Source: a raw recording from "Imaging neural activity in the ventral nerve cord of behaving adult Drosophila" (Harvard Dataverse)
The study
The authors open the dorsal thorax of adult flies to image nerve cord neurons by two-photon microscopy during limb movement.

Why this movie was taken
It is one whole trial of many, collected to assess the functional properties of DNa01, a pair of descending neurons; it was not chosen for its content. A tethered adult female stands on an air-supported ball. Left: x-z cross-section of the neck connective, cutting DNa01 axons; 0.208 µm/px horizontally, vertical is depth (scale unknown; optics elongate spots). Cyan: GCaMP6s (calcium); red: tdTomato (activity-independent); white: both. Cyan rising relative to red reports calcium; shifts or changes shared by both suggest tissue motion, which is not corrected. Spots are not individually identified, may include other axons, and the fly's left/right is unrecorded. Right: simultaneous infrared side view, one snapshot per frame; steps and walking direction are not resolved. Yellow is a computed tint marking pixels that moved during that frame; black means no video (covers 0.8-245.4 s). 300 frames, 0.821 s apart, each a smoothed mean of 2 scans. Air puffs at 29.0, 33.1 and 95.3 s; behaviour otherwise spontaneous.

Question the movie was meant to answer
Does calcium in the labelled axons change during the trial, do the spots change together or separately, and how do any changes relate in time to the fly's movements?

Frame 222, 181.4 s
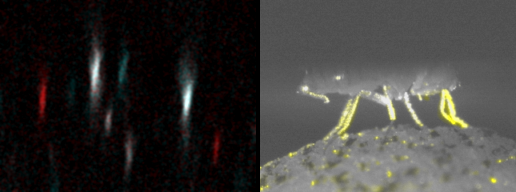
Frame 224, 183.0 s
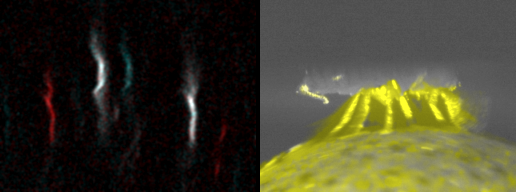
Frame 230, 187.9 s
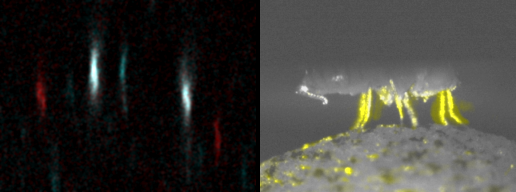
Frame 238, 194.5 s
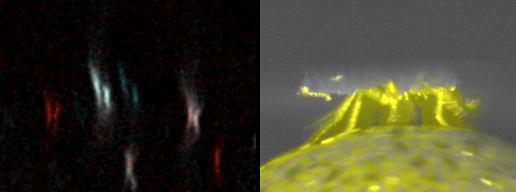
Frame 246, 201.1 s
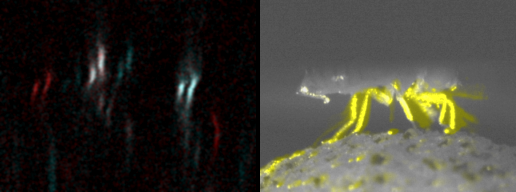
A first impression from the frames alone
GCaMP6s dominance passes from one large axon to the other inside one movement bout. Seen: at 194.5-196.2 s the strongest axon leans toward GCaMP6s while its partner climbs from a tdTomato lean. By 201.1 s the partner is clearly GCaMP6s-rich and the strongest is slightly tdTomato-leaning. Legs move throughout, and tdTomato-only and deeper double-labelled profiles do not change balance. A single walking-vigour signal with slow indicator decay cannot raise one axon and lower the other. Known: in other work right-left differences in DNa01 activity accompany turning. Inference: the handoff may mark a change of turning direction on top of shared locomotor drive.

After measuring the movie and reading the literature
Two steering axons trade activity during one walk
In one movement bout of a tethered fly, the calcium signal in one of two large neck axons fell by about a fifth while the signal in its opposite partner nearly doubled; such swaps are no more frequent than two partly independent axons would give, and turning could not be measured.

Two limits come first. Turning, the proposed cause, could not be measured here. And opposite changes in the two axons are no more common than chance pairing predicts: strict counts of 1, 1, 11 and 7 in four movies against 0.6, 1.8, 9.7 and 8.7 for time-shifted traces. What remains is one well-measured event.

DNa01 is a pair of descending neurons, one per side, linked to steering. In the flagged bout the strongest large axon's GCaMP/tdTomato ratio rises to 1.27 at frame 240, falls to about 1.03 by frames 243-245 and reaches 0.92 at 246, while its partner climbs from 0.75 to 1.44. Frame noise is 0.05-0.06 during movement, and thresholds and window width hardly matter. Upper and lower halves of each axon agree. tdTomato stays in range, and a deep double-labelled profile and a red-only profile stay flat. Tissue motion, averaging of two scans, smoothing and clipping are therefore unlikely causes. The fall in the strongest axon is modest, and its last part coincides with slowing, so this event fails my strict count of swaps in unbroken movement and passes only a looser one.

The reader argued that a single vigour signal could not do this. Axons might differ in kinetics, so I fitted shared movement drives with separate rise and decay times, some with saturation. They fit each trace (R2 0.72-0.83) and part of the balance over the whole trial (r 0.41-0.50), yet predict almost no change in this event. Movement measures saturate, so unseen changes of speed remain possible. Differing decay in pauses is weak evidence, because starting levels differ.

The economical account is a shared locomotor signal plus separately varying side signals (about 80%, inference). Correlations during movement are 0.24, 0.46, -0.50 and 0.55 in four trials from three flies, so the relation is variable, and no push-pull mechanism is shown. Streaks on the ball gave a weak correlation with axon balance in one trial of this fly and none in the other, with an unvalidated method.

The steering reading rests on print. The source paper reports left and right DNa01 only moderately correlated, both following walking, and one-sided events accompanying turns. The nearest paper opened shows DNa01 right-left calcium difference tracking rotation in ten flies, and paired recordings show the same for firing. Nothing beyond the description of this single event is new. The imbalance outlasting the bout into standing is a loose end seen in one pause, which indicator decay or unequal resting ratios may explain.

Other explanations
1. Shared walking vigour with different kinetics or gain per axon (about 10%). For: ratios correlate at 0.67 over the trial; the model explains part of log(A/B) overall. Against: 4 of 4 movement measures miss this swap. Decay rates are weaker evidence than I first gave: the relative rate changes between the pause before (A -0.067, B -0.181 per s) and after (A -0.196, B -0.141), and across 8 pauses of this trial A is clearly faster in 4 and B in 3, with 1 tie, but different starting levels and floors could do this.
2. Tissue motion, focus shift or bleed-through (under 5%). For: images are strongly distorted. Against: stable tdTomato, flat controls, agreement of upper and lower halves.
3. Decay of an older A signal plus a late B response to walking (about 10% as the whole story). For: A was already raised and B low at bout onset, and the last A value falls as movement ends. Against: A rises from 1.00 to 1.27 at bout onset and then falls while the moved-pixel fraction stays high.
4. One profile is not DNa01 (about 10%). Spots are unidentified; size, mirrored position and locomotor activity favour the pair.
5. Side-specific signal unrelated to turning, such as sideways stepping or posture (about 20%). Not excluded; the source reports sideways as well as yaw rotation.

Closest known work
Nearest: PMC12778575 (opened, passages). Same: DNa01 calcium with a red reference on a ball; more activity in walking; right-left difference linearly related to rotational velocity in 10 flies. Differs: other preparation and indicator, yaw measured, population averages.

PMC6197219 (opened; source). Same: same dataset, partly independent left and right DNa01, one-sided events with turning. Differs: event averages, no stated within-bout exchange in the passages read.

PMC12279373 (opened, passages). Same: paired recordings of both DNa01 cells relate rotation to the right-left firing difference; a see-saw model. Differs: electrophysiology; anti-correlation and see-saw set out mainly for DNa02.

PMC9605690 (not opened): descending neuron populations during behaviour; only the opening was seen.

Left as new: only the description of this one event.

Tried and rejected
- Signed yaw from ball images: snapshots are 0.82 s apart, too far for optic flow. Streak orientation in the motion tint was fitted with a rolling-sphere model. Fitted ball radius differed between two trials of the same fly (281 vs 332 px), one trial gave a weak correlation and the other none, and there is no positive control. Inconclusive. The outline fit failed for the other two flies.
- Excess of reciprocal events: tested against time-shifted traces, not found in 4 of 4 movies. My first report used these counts as support without this null; they support separate variation only.
- Shared movement drive with axon-specific kinetics and nonlinearity: does not reproduce the swap.
- Saturation, threshold, window, sub-region: no influence on this event. Elsewhere green clipping is common (more than 5 clipped pixels in 16-34% of frames for all but one axon), which may compress peaks.
- Averaging: each frame is a smoothed mean of 2 scans, so it mixes two moments and doubles images under motion, but both channels share it and it cannot make opposite trends in two axons over 6-8 frames. The clip limits were the first reader's choice of frames, which overstates how typical the event is.

